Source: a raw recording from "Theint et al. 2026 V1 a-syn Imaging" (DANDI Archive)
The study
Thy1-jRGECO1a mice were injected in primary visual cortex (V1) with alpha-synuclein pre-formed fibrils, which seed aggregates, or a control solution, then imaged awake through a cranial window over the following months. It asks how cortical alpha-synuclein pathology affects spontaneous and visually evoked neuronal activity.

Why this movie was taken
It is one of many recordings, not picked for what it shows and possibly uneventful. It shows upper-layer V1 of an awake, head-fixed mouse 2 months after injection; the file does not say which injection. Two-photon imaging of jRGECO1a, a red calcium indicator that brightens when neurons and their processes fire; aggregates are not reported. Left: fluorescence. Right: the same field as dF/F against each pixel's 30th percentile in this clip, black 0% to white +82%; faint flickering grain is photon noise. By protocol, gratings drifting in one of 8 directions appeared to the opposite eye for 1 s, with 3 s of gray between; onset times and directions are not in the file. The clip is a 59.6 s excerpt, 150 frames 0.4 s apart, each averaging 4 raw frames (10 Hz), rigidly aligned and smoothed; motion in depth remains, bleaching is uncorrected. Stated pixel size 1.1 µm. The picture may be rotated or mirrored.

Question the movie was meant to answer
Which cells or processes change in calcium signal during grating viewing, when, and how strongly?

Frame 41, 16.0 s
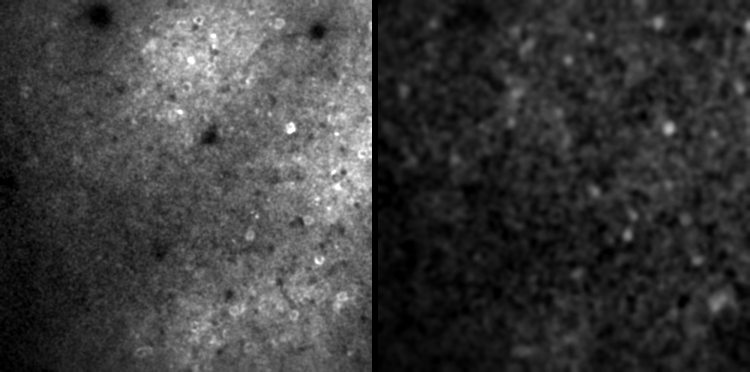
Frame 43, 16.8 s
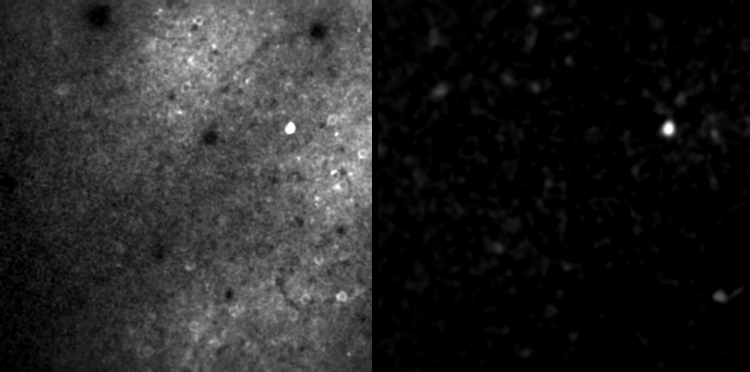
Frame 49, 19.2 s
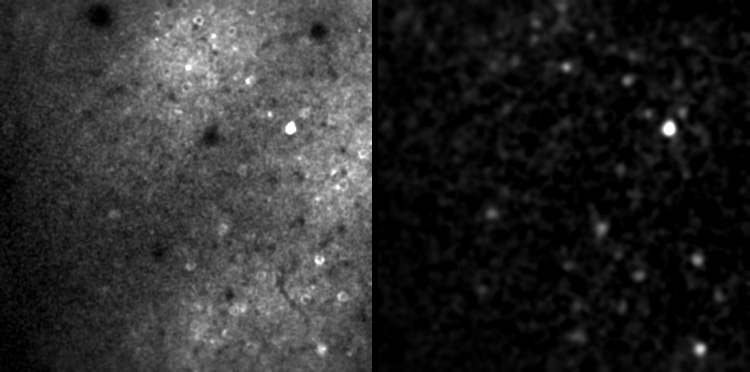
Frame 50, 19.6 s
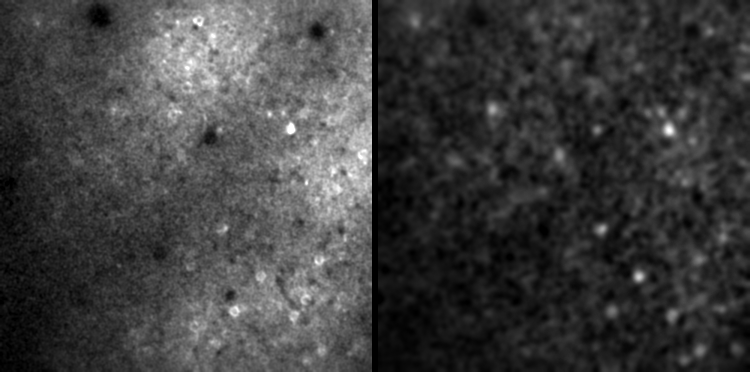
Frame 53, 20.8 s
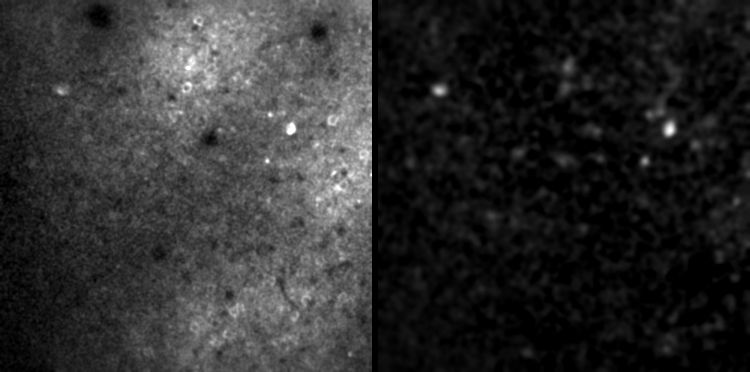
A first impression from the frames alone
Several neurons fire again about 32 s later, the length of one full set of 8 directions. Seen: the soma well below the vessel is raised at 16.0 and 48.0 s, and at 23.6 and 56.0 s. The soma just below the vessel is raised at 24.8 and 56.0 s. By the notes, the dimmer-side soma is raised at 16.8 and 48.8 s, and at 24.8 and 56.8 s. The lower-border soma is raised at 27.2 s and again at 58.8-59.6 s. Established: the protocol has 8 directions every 4 s, so a fixed order would repeat after 32 s. Inference: direction-tuned responses could appear as a lag of 8 cycles, which would recover part of the stimulus order without onset times. Caution: cells locked to a 4 s rhythm and active in many cycles give such pairs by chance, and there are unpaired events (44.0 s for the first cell, 20.8 and 36.8 s for the dimmer-side one).

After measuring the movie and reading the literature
V1 neurons repeat their pattern every 32 seconds
In this movie and two of the five others, the mix of visual-cortex neurons firing to each grating came back 32 seconds later, as expected if 8 gratings were shown in one repeated order to cells that each prefer certain directions; the stimulus log needed to prove it is missing.

First, what could not be done: no stimulus log is deposited and only 59.6 s excerpts were available, so the cause is inferred from timing. Also, two of the four other grating movies do not show the effect.

Many neurons in mouse visual cortex respond strongly to gratings drifting in some directions and weakly to others. If 8 directions are shown every 4 s in a fixed order, each cell meets its favourite again after 32 s. The first reader saw a few such pairs by eye and asked whether they were chance.

The pairs are real: 4 of 4 named cells have at least one, after neuropil subtraction. Each of three cells (A, C, D) also has events that are not repeated, and no cell alone passes a 5% false-discovery limit.

The population gives the answer. Over 115 active cells, the pattern in one 4 s cycle resembles that 8 cycles later (r=0.17; 5 of 6 cycle pairs positive) and not those 7 or 9 later (-0.16, -0.18). Shuffling whole cycles, which keeps the 4 s rhythm, gives p=0.0005; shuffling only the second set's order gives p=0.00015. Lag 8 beats lags 7 and 9 in 70 of 115 cells, against about 38 expected.

Could processing have made it? Averaging 4 frames spans 0.4 s and cannot create a 32 s lag; no frames are duplicated. It holds in each half of the field, without neuropil subtraction, and with cells picked from the first 32 s only. Regressing out neuropil roughly halves it but leaves the peak; brightness and, in two movies, neuropil also favour lag 8, so some signal is shared across the field. A single plane was imaged, without projection.

It repeats in another field from the same session and in another mouse (7 of 7 cycle pairs in each), and not in the spontaneous movie (1 of 7). It fails in 990 (1 of 7) and 781 (2 of 7), where locking to 4 s is weak or not clear. Weak drive or another order could explain those.

The best explanation, for the three positive movies, is tuned responses to one repeated order. Steps of 45 or 135 degrees would fit the greater dissimilarity 8 s apart than 16 s apart (p=0.006, 0.025, 0.006), but the contrast was chosen afterwards and one-slot neighbours fit poorly.

The record does not state the order and the preprint could not be opened. Showing directions in order is ordinary: another V1 study did so with 12. The result is expected tuning, useful mainly for recovering relative stimulus labels. It says nothing about alpha-synuclein.

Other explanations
1. Chance pairs of cells locked to 4 s: rejected for the population (p=0.0005; p=0.00015), not for any single cell (0 of 115 pass FDR). Likelihood 0.01.
2. Brightness, depth motion or neuropil. For it: whole-frame brightness in this movie has its highest autocorrelation at lag 8 (0.51, but 0.49 at lags 1 and 4); neuropil alone peaks at lag 8 in 977 (0.23) and 950 (0.17), though not here (0.035); regression halves the effect. Against: the peak survives regression in all three. Neuropil may itself be tuned. Likelihood 0.03.
3. Spliced or repeated frames: none. <0.01.
4. Slow autocorrelation of each cell: circular-shift p=0.0003 in each of the three. 0.01.
5. Order re-randomised every block: p=0.00015, 0.00005, 0.00005. 0.01 for these movies; open for 990 and 781.
6. A fixed but arbitrary order in place of 45/135 deg steps: gives the same 32 s lag. About 0.4, a sub-question of the main explanation.
7. Something else with a 32 s period, or learned sequence activity: untested without the log. 0.02.

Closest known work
Nearest opened: PMC8397766 (passages): mouse V1 two-photon, 8 repeats of 12 grating directions 'presented in order', 2 s on, 4 s gray, with stable grating responses. Same: a fixed order repeated, reliable responses. Differs: GCaMP6s, known stimulus times. What is left as new: only that these deposited files, which lack a log, show a fixed-order signature.
PMC6181368 (passages): Thy1-jRGECO1a mice, tuned V1 cells, 8 directions; anesthetised; no order stated in the passages read.
PMC9981605 (passages): random and rotating grating sequences in V1, larger gain to unexpected ones; 4 Hz, no gaps.
PMC8643497 (opened): alpha-synuclein cortex imaging in vivo; no match for gratings, visual stimuli or orientation.
PMC11785254 (opened): alpha-synuclein seeds; no match for gratings or visual stimuli.
PMC10849505 (opening only): learned sequence timing in V1.

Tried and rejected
Aligning 977 and 978 to follow the same cells: fields do not match. Asking from 8x8 slot matrices whether recordings share a starting direction: no clear rotation. Lag 4 as an orientation signal: p=0.05 in 978, 0.007 in 950, 0.17 in 977, suggestive only. Single-cell FDR: 0 of 115 here, 50 of 134 in 977, 5 of 87 in 950, 0 of 87 in 990, 0 of 68 in 781, 0 of 91 spontaneous. In 990 neuropil regression leaves lag 8 as the largest of 12 lags, but only 0.040 against 0.034, and the cycle test is negative; not counted as a repeat.

